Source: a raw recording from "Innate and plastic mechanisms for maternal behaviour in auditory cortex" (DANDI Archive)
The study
Mouse pups away from the nest emit ultrasonic distress calls, and virgin females can learn to retrieve them while co-housed with a mother and litter. The authors image calcium in excitatory or inhibitory neurons of female auditory cortex while playing tones, pup calls and tempo-morphed calls, to ask how much call sensitivity is innate and how experience and oxytocin shape it.

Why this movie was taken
It is one of many recordings comparing stages of co-housing. This C57BL/6 virgin is pup-naive, at baseline; she was later co-housed and tested for retrieval every 12 hours. Prototypical calls (most common interval between syllables; session name lists 71b, j6a, 61f) were played, but sound times are not stored. One grey panel shows in vivo two-photon imaging of a calcium indicator (type not recorded) in inhibitory neurons; cells brighten as calcium rises with firing. The clip covers 0 to 59.14 s (232 frames, about 0.26 s apart), from raw frames 123-356 of 1220. It is a 3-frame (0.8 s) running mean, lightly smoothed, at fixed contrast, with no motion or bleaching correction; shifts of the tissue can also change brightness. Scale not recorded; the view may be rotated or mirrored.

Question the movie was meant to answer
Do inhibitory neurons in a pup-naive female's auditory cortex change their calcium signal while prototypical calls are played, and if so which cells and how?

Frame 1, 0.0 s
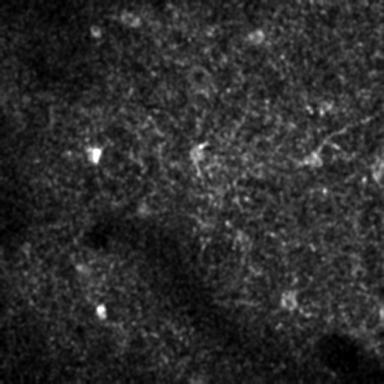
Inhibitory neurons in the auditory cortex of a pup-naive female are shown here, a sparse population that in mouse cortex releases GABA onto nearby excitatory cells and onto one another, setting how strongly and how precisely in time the circuit answers sound. When such a neuron fires, voltage-gated channels admit calcium, which binds the indicator and brightens the cell; the rise is quick, but decay usually takes a second or so, so single syllables will probably blur together. The experiment asks whether prototypical pup calls already engage these cells before maternal experience.

About ten somata stand out from a dim mesh of labelled dendrites and axons. Several are rings with dark centres, as expected when indicator fills the cytoplasm but stays out of the nucleus. One neuron sends a long, slender, slightly beaded process away from its soma, with a shorter branch beside it, so its dendrite can be followed along with its cell body. Two compact somata are brightest and look filled; they could be active, or simply carry more indicator or resting calcium, which one frame cannot separate. The unlabelled dark band and round gap are probably blood vessels or their shadows. This is the starting reference, and no response can be claimed yet.

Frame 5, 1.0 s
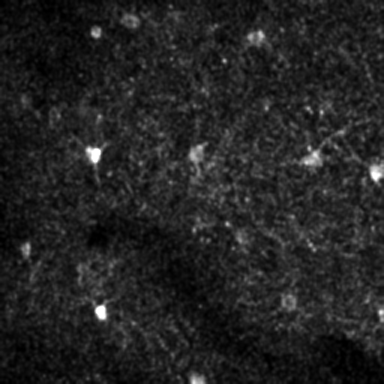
The labelled axons and dendrites lose calcium signal together after an early peak while some somata keep rising, so this second probably shows the tail of a shared burst of inhibitory activity, with some depth change possible. The neuropil mesh is brightest near 0.3 s and is about 30% dimmer by 1.0 s. The central neuron follows it, peaking at 0.5 s and then dimming. The edge neuron instead brightens about threefold, and the tissue hardly moves sideways, so interneurons firing at different moments is a fair explanation.

Depth change is not excluded, because a faint ring-shaped soma is lost and new lengths of dendrite appear. However, neurites that fill with calcium can also emerge from the dark, and those that empty can vanish.

The frames show more anatomy: one of the brightest somata now extends three thin processes, a multipolar shape common among cortical interneurons. A process also runs from the edge neuron toward the short branch beside the long dendrite, so that branch could belong to either cell. Without sound times, no call response can be claimed.

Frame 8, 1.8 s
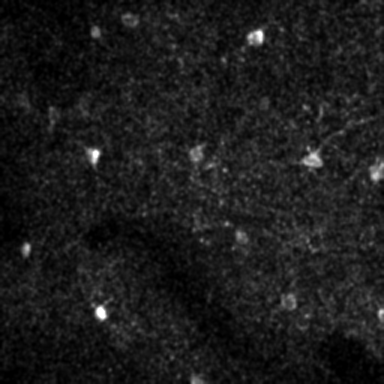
The inhibitory neuropil finishes its decay, which looks more like calcium being cleared after a shared burst than tissue moving. Its signal falls smoothly and is close to its resting level by 1.8 s, about 1.5 s after the peak, a course typical of many calcium indicators. The edge neuron now declines as well, by about two fifths from its 1.0 s peak, and the multipolar neuron dims and loses sight of its thin processes, so the later-peaking cells seem to decay in turn.

The uppermost bright neuron does the opposite: it nearly doubles while the field dims. It could be firing more, perhaps as inhibition from its neighbours fades, or more of its cytoplasm could have entered the plane. A faint round soma also emerges between it and the long-dendrite cell, and that cell regains a crisp rim around a darker nucleus, so a small depth change probably adds to the picture. The rise cannot be tied to a call without sound times.

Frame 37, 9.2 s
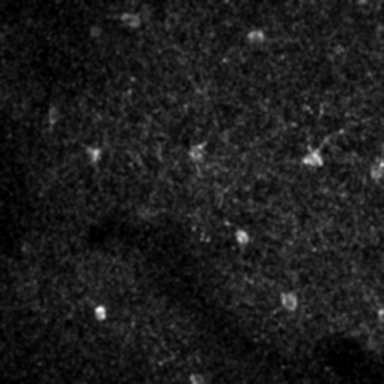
The small soma below the central neuron probably fires a strong burst, the largest somatic event so far. After weak rises near 3 and 5.9 s, it climbs between 7.9 and 8.7 s to almost four times its 1.8 s signal, then loses about half by 9.2 s. Its centre stays put, and the ring-shaped soma near the round gap changes little. Fast rise, slower decay and a fixed outline are what calcium entry should produce.

The burst coincides with the largest sideways jolt of the interval, about a fifth of that soma's width. Movement may carry in a better slice, but it may also drive the cell: in mouse visual cortex, running raises activity in all three major interneuron classes during visual stimulation [PMC5030095].

The edge neuron is almost absent from 3.1 to 7.9 s and then returns, while the multipolar neuron and the compact soma across the vessel-like band are dimmest near 8.5 s. Depth change could do this, yet cells with a dim-at-rest indicator can also nearly vanish when quiet. The uppermost neuron peaks again near 7 s, then dims and becomes cap-shaped. No call response can be assigned.

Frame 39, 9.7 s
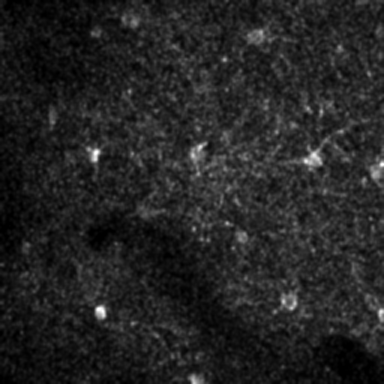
The inhibitory neuropil begins a shared calcium rise, and this reads better as network activity than as movement. The mesh of axons and dendrites brightens by about a third within half a second, across the whole labelled field, while the tissue holds still sideways. The central, multipolar and edge neurons brighten with it. Synaptic drive reaching many interneurons at once would do this, and filling with calcium would also make thin neurites stand out. In other cells, such a neuropil signal follows the collective spiking of the labelled population [PMC6338468].

The small soma below the central neuron is meanwhile ending its own event. It has fallen without interruption since 8.7 s and reaches a faint disc, as calcium should after a burst, so its fade supports firing more than loss of focus. The uppermost neuron also pales, from a cap to a diffuse disc; it may be less active or partly out of plane.

The long-dendrite cell shows a second, straight process toward the central neuron, perhaps lit by the same drive. A sound could have started the rise, but its time is not stored.

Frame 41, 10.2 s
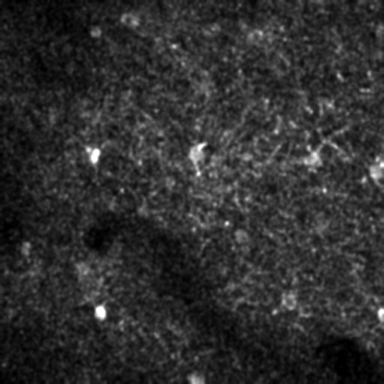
The labelled interneurons reach the peak of a shared calcium surge, with the neuropil at about twice its level of a second earlier. The central neuron's soma, upper process and bead-ended lower process strengthen together within nearly the same outline, as expected when calcium rises throughout a cell. The multipolar and edge neurons rise too. The tissue barely moves sideways, and a change of depth should not double the signal of a mesh that fills the whole slice, so common synaptic drive is the better explanation.

The surge comes about 10 s after the bright neuropil at the start of the clip, and many of the same neurites are lit. A network activated twice in the same way would look like this; two returns to one depth are harder to reconcile with the doubled signal.

Not every cell joins. The long-dendrite cell brightens little, and the uppermost neuron breaks into faint patches, through inhibition or a slight change of plane. A branch now seems to fork from the long dendrite, though it points at the edge neuron, so its owner is uncertain. A call could be the trigger, but sound times are missing.

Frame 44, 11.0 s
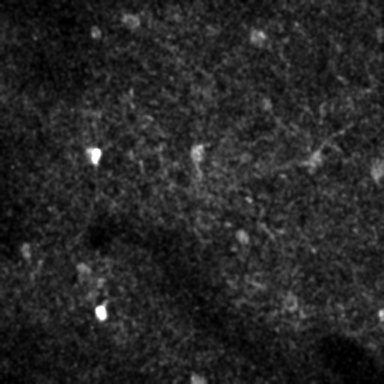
The shared surge in the inhibitory network ends, and its fall looks like calcium clearing from axons and dendrites. The neuropil loses about a quarter of its signal between 10.2 and 11.0 s, mostly after 10.5 s, and the central and edge neurons peak at 10.5 s and then dim with it. The central neuron's hooked upper process disappears as the signal drops, which emptying of calcium can explain as well as a change of slice.

The multipolar neuron does not follow. It keeps brightening to 11.0 s and looks fuller, with a thin descending process, so its calcium peaks later than the neuropil. A late bout of firing or slower clearance in that soma would do this, and a similar lag could explain the edge neuron's late peak near the start of the clip.

The uppermost neuron and the small soma below the central neuron begin to recover as the surge fades. The tissue shifts slightly sideways near 11.0 s, so movement may contribute there. The order of neuropil first and somata later is consistent with an evoked sequence, but no call can be assigned.

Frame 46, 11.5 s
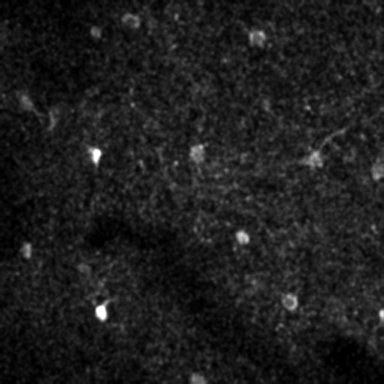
The inhibitory network settles after its surge while individual cells behave differently. The neuropil is nearly back to its resting level about 1.3 s after the peak, and the central and multipolar neurons dim. The small soma below the central neuron now brightens, reaching more than twice its 10.5 s signal while staying compact and in place, so renewed firing is likely.

That rise again accompanies a sideways jolt of the tissue, as its larger event near 8.5 s did. Firing linked to the animal's movement and a better slice through the cytoplasm are both possible.

The ring-shaped soma near the round gap sharpens around its dark nucleus, and the uppermost neuron changes from a disc to a rim. Near the edge opposite the edge neuron, a soma and curved neurite emerge together. They could have come into the plane, or could be quiet cells that gain calcium late after the surge. The long-dendrite cell keeps a crisp upper dendrite as the side branch fades, so the decline is not uniform. No call response can be assigned.

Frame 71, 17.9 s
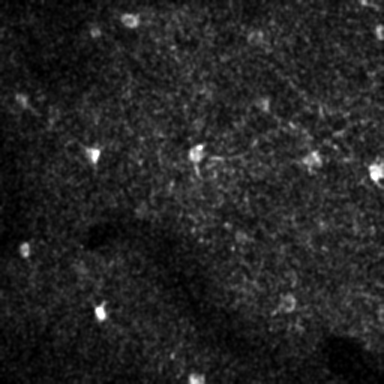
The interneurons pass from a restless period into a still one, and different cells are active in each. The small soma below the central neuron falls after 11.5 s, then peaks again at 13.8 s, just after another sideways jolt, while the uppermost neuron brightens and the multipolar and central neurons are dim. Firing that accompanies the animal's movement, or a slice that returns with each movement, could explain this coupling.

From about 14.5 s the tissue lies almost still sideways. The small soma and the uppermost neuron fade, while the edge neuron rises to more than three times its 13.6 s signal by 17.9 s, the central and multipolar neurons climb with it, and a second soma appears at the field's edge. The neuropil rises slowly as well. A change of behavioural state, with some interneurons more active at rest and others during movement, would produce such opposed trends; mutual inhibition could sharpen them.

The plane may also relax to a new depth when the animal rests: a long neurite appears beside the central neuron and the long-dendrite cell's dendrite fragments. Neither trend can be tied to a call.

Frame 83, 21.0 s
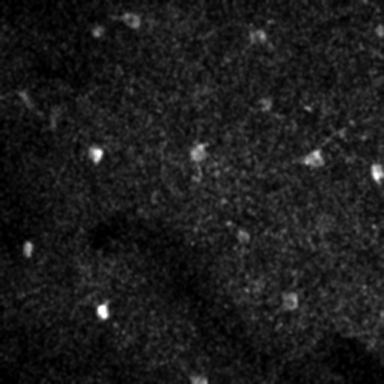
The still period holds until about 20 s, and the central neuron's calcium then falls before the tissue moves. Its soma peaks at 19.2 s and has lost about two fifths by 20.2 s with little sideways shift, so a drop in firing is the simpler reading of this first decline. The second edge soma peaks with it and also starts down early. The neuropil has a broad peak at 18.4 s and a smaller one near 20.1 s, roughly 10 s after the surge at 10.2 s but far weaker.

After 20.2 s the whole field shifts sideways, by about a fifth of a small soma's width, and the edge and multipolar neurons and the neuropil dim together. That later loss could be movement, depth change or the end of a resting state.

The uppermost neuron starts to recover, whereas the small soma below the central neuron stays faint. The two therefore do not simply trade places with the central neuron as a pair.

The long-dendrite cell shows a connected dendrite and side branch at 18.4 to 18.9 s, supporting the fork, and later looks broader. No call response can be assigned.

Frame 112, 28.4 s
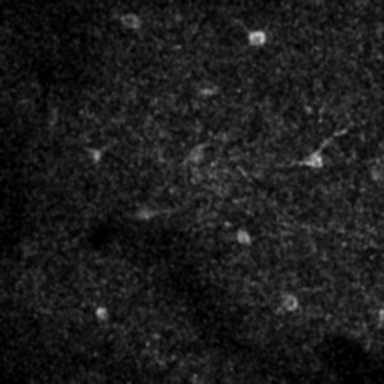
The interneurons return to the pattern seen when the tissue is restless. By 22.3 s the edge and multipolar neurons have lost more than half their signal and the uppermost neuron has doubled. The small soma below the central neuron then gives a discrete calcium-like event, tripling between 21.8 and 22.8 s and decaying over the next second. It coincides with the largest sideways displacement so far, again linking this cell to movement.

A broad but weak neuropil rise at 24.6 s is joined by the long-dendrite cell's soma and dendrite, so brief shared drive is possible; it is far smaller than the 10.2 s surge.

A beaded process, probably an inhibitory axon, lights up between the central neuron and the small soma from about 26.4 to 27.7 s. Spikes travelling along the axon could do this, although such a thin fibre is also easily lost by a small depth change.

The soma near the opposite edge fades away, the multipolar neuron shrinks to a small body, and an elongated soma with a neurite appears beside the vessel-like band by 28.4 s. Quiet cells or a new slice would look alike here. No call response can be assigned.

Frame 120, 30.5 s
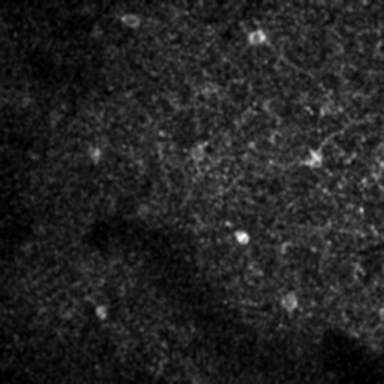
The inhibitory network starts another broad calcium rise while the small soma below the central neuron fires, or comes into better focus, slightly ahead of it. The small soma sags until 29.7 s, then doubles by 30.2 s and stays high at 30.5 s with its outline unchanged, as a burst of calcium entry would look. Its rise again overlaps a sideways jolt, so movement-linked activity remains a good alternative to a response to sound.

The neuropil is flat until 30.0 s and then gains about a third by 30.5 s, strongest around the long-dendrite cell. That cell's dendrite can be followed farther, a short process emerges from it, and the uppermost neuron gains a thin process. Neurites filling with calcium would appear in this way, as they did at the start of the 10.2 s surge, and the broad rise is harder to explain by a change of slice.

The multipolar neuron and the elongated soma beside the vessel-like band fade, so not all cells take part. If this is the same kind of surge, the mesh should peak and decay within about a second. No call can be assigned yet.

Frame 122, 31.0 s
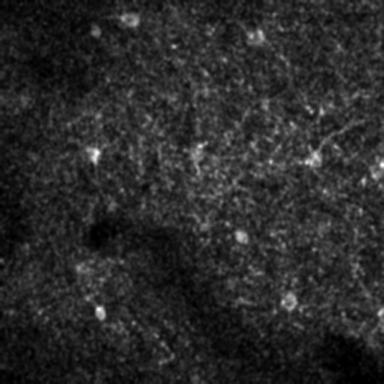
The inhibitory network peaks in a surge like those at 0.3 and 10.2 s. The neuropil reaches its maximum at 31.0 s, about 1.7 times its level before the rise, and many of the same axons and dendrites are lit as in the earlier surges. This peak comes 20.7 s after the previous one, about twice the interval between the first two, so a repeating trigger such as a sound on a fixed schedule is plausible. Shared synaptic drive explains the recurring pattern better than chance returns to one depth.

Several somata join: the multipolar neuron doubles and shows a thin descending process, the central neuron brightens modestly and regains its lower process, and the ring-shaped soma near the round gap brightens. A round soma and a beaded neurite also stand out across the vessel-like band.

The small soma below the central neuron decays by about a third over the same half second, an ordinary rate for calcium clearing after its burst, and the uppermost neuron pales. These two are out of step with the surge, so the network is not simply brightening as a whole. The trigger cannot be confirmed without sound times.

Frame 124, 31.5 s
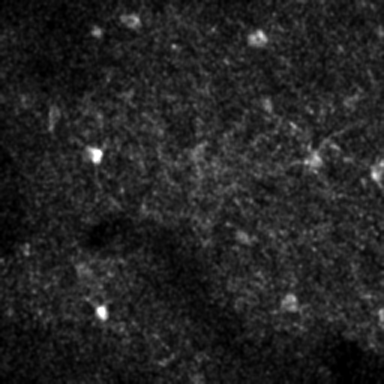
The surge is already leaving the inhibitory neuropil, but calcium in several somata is still climbing. The mesh loses about a fifth of its signal between 31.0 and 31.5 s. The multipolar neuron meanwhile rises by more than half, the compact soma across the vessel-like band brightens strongly, and the edge neuron brightens too. The multipolar neuron also kept rising after the 10.2 s surge, so neuropil first and somata later looks like a repeated activation sequence, perhaps because axons and dendrites fill and clear faster than cell bodies.

Movement is not absent. The tissue begins to shift sideways near 31.5 s, an elongated soma emerges near the multipolar neuron, and a faint one returns between the uppermost and long-dendrite cells. These could be late-firing cells becoming visible or cells entering the plane.

The small soma below the central neuron keeps fading while the uppermost neuron begins to recover, so these two do not act as one group. The long dendrite fades as short neurites sharpen around its soma. A sound-evoked sequence is possible but cannot be assigned.

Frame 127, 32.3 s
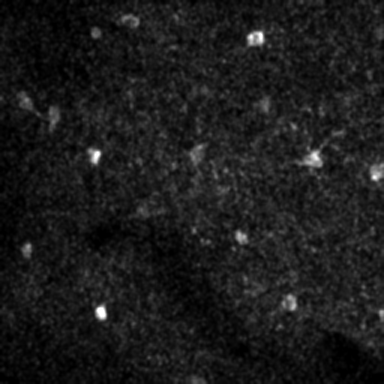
The inhibitory network settles after its surge and passes through a state much like that at 11.5 s. The two moments share a phase: each falls about 1.3 s after a neuropil peak. In both, the mesh is back near rest, the multipolar neuron loses its descending process, the ring-shaped soma near the round gap shows its nucleus, and a soma with a neurite stands out near the edge opposite the edge neuron. A stereotyped sequence of activity after each surge explains that match at least as well as tissue returning to one depth, although a stereotyped movement after a sound could also produce it.

The small soma below the central neuron nearly doubles from its low point at 31.5 s as the tissue jolts sideways again, in keeping with its earlier coupling to movement. The uppermost neuron keeps brightening and becomes a rim around its nucleus.

The long-dendrite cell's soma strengthens while the neuropil falls. Its dendrite breaks into segments, so a fuller cut through its cytoplasm could contribute alongside calcium entry. No call response can be assigned.

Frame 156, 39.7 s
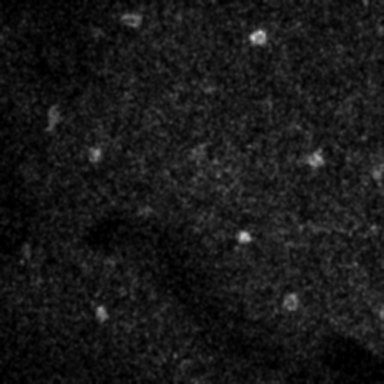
The small soma below the central neuron fires strongly, by the best evidence available here. It is dim at 33.5 s, more than doubles by 34.8 s, and loses nearly half its signal by 35.6 s. Its position and size hardly change, and neither the ring-shaped soma near the round gap nor the uppermost neuron follows it. A second, smaller event peaks near 37.5 s. Several spikes close together followed by clearance would give this shape.

Both events come within about half a second of sideways jolts of the tissue. Activity driven by the animal's own movement is therefore as plausible as a response to sound, and a small depth change may exaggerate it.

The beaded axon seen near 27 s lights up again in the same place at about 35.8 to 36.4 s, just after the first event, while the neuropil stays near rest. A burst in that one fibre is likely, since its path is unchanged, but focus could also reveal it.

The multipolar neuron and the compact soma across the vessel-like band fade over the interval, the edge neuron nearly disappears before partly returning, and the long dendrite is lost around the peak. No call response can be assigned.

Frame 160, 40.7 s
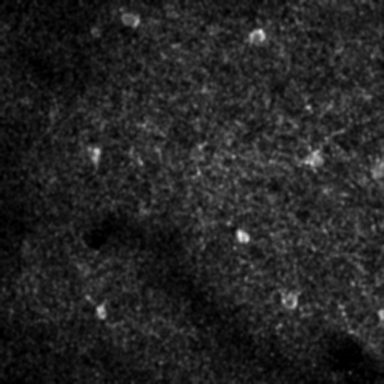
The inhibitory network begins a new shared calcium surge. The neuropil is at its resting level until 40.2 s and then gains more than half within half a second, across the labelled field. A sideways jolt at 39.7 s is over by 40.2 s, and the tissue holds still while the mesh brightens, so movement is a poor explanation for the rise itself. As in the earlier surges, thin neurites appear as they fill: the long-dendrite cell's oblique dendrite, the multipolar neuron's descending process and a beaded neurite near the round gap. The onset comes nearly 10 s after that of the surge that peaked at 31.0 s, close to the spacing of the first two.

The small soma below the central neuron is slightly ahead of the mesh, brightening by about a quarter by 40.5 s, soon after the jolt. Its outline narrows and tilts a little, so focus may contribute.

The soma opposite the edge neuron fades almost completely, and the uppermost neuron opens into an incomplete rim. Those cells may fall silent or be leaving the plane. A sound is a plausible trigger, but its time is not stored.

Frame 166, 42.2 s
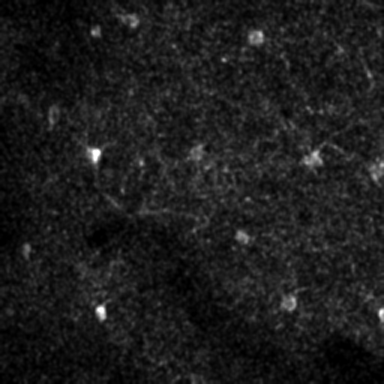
The shared surge peaks in the inhibitory neuropil at 41.0 s and is almost gone by 42.2 s, again leaving somata that stay active longer. The mesh reaches nearly twice its resting level and then decays over about a second. The multipolar neuron rises through the peak to a plateau at 41.2 to 42.2 s in nearly the same outline, and the compact soma across the vessel-like band follows. The same order was seen after the 10.2 and 31.0 s surges, so sustained spiking after shared drive is now a good explanation for the multipolar neuron.

Peaks at 0.3, 10.2, 31.0 and 41.0 s are spaced by close to 10, 21 and 10 s. That regularity suggests an external schedule such as sound trials, although an interval near 20 s held only a weak rise and sound times are missing.

Depth or late activity could explain the elongated soma beside the multipolar neuron at 41.7 s and the long neurites that appear. The central neuron brightens only modestly, much less than at 10.2 s. The small soma below the central neuron falls by about two fifths, mostly by 41.2 s, consistent with calcium clearing.

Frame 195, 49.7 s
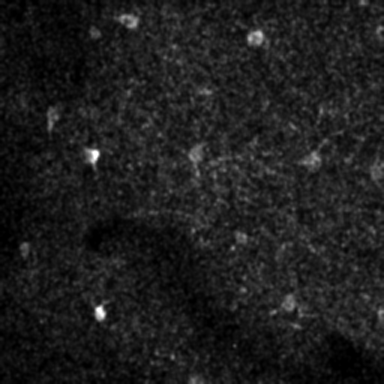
The small soma below the central neuron goes through two long bouts of probable firing with a network surge between them. It nearly triples by 43.3 s, sags to about 111 to 116 at 44.8 to 45.3 s on a scale where its peaks are near 200, rises again at 46.1 to 47.1 s, and is faint by 48.4 s. It stays compact and in place, and the ring-shaped soma near the round gap does not follow it. Each bout comes with a sideways displacement of the tissue, so movement-related activity is the leading alternative to a sound response.

The neuropil surges briefly at 44.3 s, to about 1.5 times its resting level. This comes only 3.3 s after the 41.0 s peak, off the earlier spacing of about 10 s, so not every surge fits a regular trigger. The beaded axon between the central neuron and the small soma lights up with it, brightest near 44.8 s, along the same path as at 27 and 36 s.

The multipolar neuron and the compact soma across the vessel-like band are dim at 46.1 s and recover by 49.7 s, as the tissue becomes still. That resembles the change at 15 to 18 s and could reflect a return to rest, or to another depth. No call response can be assigned.

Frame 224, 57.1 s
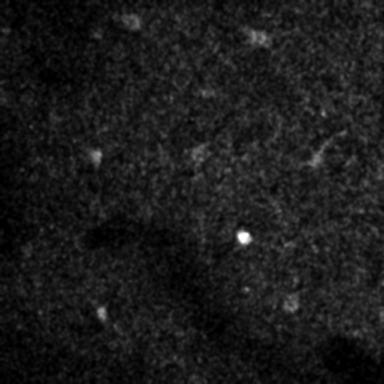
The interneurons spend about six seconds in a still period, and a different set of cells is active than during movement. The second edge soma, first seen at 17.9 s in the previous still period, rises about fourfold between 49.7 and 52.5 s, holds, and falls from 55.6 s. The multipolar neuron stays bright, the central neuron keeps its processes, and the small soma below the central neuron stays faint. Cells favoured at rest and cells favoured by movement would account for both still periods. The second edge soma lies at the margin of the field, so a small shift could also bring more of it into view. A modest neuropil rise near 51 s fits the earlier spacing of about 10 s.

From 56 s the tissue shifts sideways by about a quarter of a small soma's width. The small soma climbs to about four times its 55.6 s signal by 57.1 s, while the edge, multipolar and central neurons dim and the soma above the vessel-like band is lost. The long-dendrite cell narrows onto a curved dendrite and the uppermost neuron's rim becomes ragged, so the slice probably changes too. Firing with movement and improved focus cannot be separated, and no call can be assigned.

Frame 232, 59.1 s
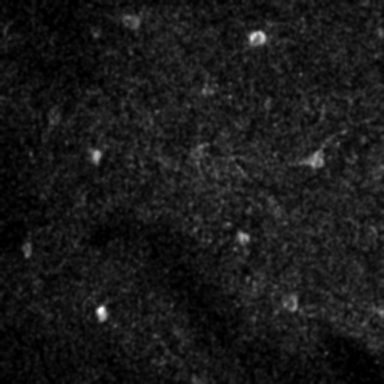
The small soma below the central neuron ends its event with a decay that calcium clearing can explain. It loses nearly half its signal between 57.3 and 57.9 s and is faint by 58.4 s, while the tissue returns toward its earlier sideways position. In the same second the multipolar neuron, the compact soma across the vessel-like band, both edge somata and, weakly, the neuropil brighten, then most of them fall again by 59.1 s. The uppermost neuron becomes a bright, closed rim around its nucleus. The exchange again follows the end of a movement: the small soma gives way to cells that were bright at rest.

The long-dendrite cell briefly shows its forked dendrite and then its straight process toward the central neuron, so some change of slice is likely as well.

Across the clip, the neuropil surges at 0.3, 10.2, 31.0 and 41.0 s are the best candidates for responses to calls because of their near-regular spacing. The small soma's events follow movements instead. Sound times would be needed to settle either case.

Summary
Cortical inhibitory neurons release GABA onto excitatory cells and one another, shaping how strongly and precisely the circuit answers sound. Spikes admit calcium, which brightens the indicator. In this clip, three patterns stand out. First, the mesh of labelled axons and dendrites surges together to 1.7 to 2 times its resting level, peaking at 0.3, 10.2, 31.0 and 41.0 s, with a weaker surge at 44.3 s. The first four light many of the same neurites, and the complete surges rise and decay in about a second each; the central neuron joins strongly at first, and the multipolar and compact somata peak later. Second, the small soma below the central neuron has large, in-place events, the strongest at 8.7, 34.8, 43.3, 46.1 and 57.1 s, near sideways jolts of the tissue. Third, in still periods (14.5 to 20 s and 48 to 56 s) that cell is quiet while the central and multipolar neurons and a soma at the field's edge are brighter. Small depth changes occur, since cell outlines alter, but the fine mesh is as similar after 47 s as after 3 s and its resting level is steady, so neither progressive depth drift nor bleaching dominates.

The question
Inhibitory neurons do change their calcium signal in this naive female, but the movie cannot prove that calls cause it. The best candidates are the neuropil surges. The four largest fall within one frame of a common 5.1 s schedule, which random timing would match in fewer than 1 in 100 trials; this was noticed after the fact, and the 44.3 s surge is off it. In a tone session from the same mouse, in a similar-looking field five days into co-housing, neuropil surges keep to the same 5.1 s schedule, which points to timed sounds. Most schedule slots here show little or nothing, so any response varies from trial to trial. The small soma's events keep no such schedule and probably accompany movement. Startle, or movement triggered by sound, could contribute to either pattern. Suppression by calls cannot be judged.

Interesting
1. The neuropil surges may be collective interneuron firing evoked by calls; in striatal cholinergic interneurons a neuropil signal reflects population spiking [PMC6338468]. Confidence that they are calcium is moderate to high, and that sound drives them moderate. Aligning all trials to stored sound times, with silent trials, would test it.

2. The small soma may be a movement-activated interneuron. In visual cortex, running raises activity in VIP, somatostatin and parvalbumin cells during visual stimulation [PMC5030095]. Axial movement of a few microns changes somata relatively little but fine processes considerably [PMC7318612], which favours activity in this soma. Confidence is moderate. Video of the mouse and a calcium-insensitive second fluorophore would test it.

3. A single beaded process, probably an inhibitory axon, lights up along one path near 27, 36 and 44.8 s. It may carry bursts from a cell outside the plane, or slip in and out of focus. Confidence is low to moderate. Multi-plane imaging would separate these. The filled look of the brightest somata is no evidence for indicator in their nuclei, because they reach the ceiling of the display.

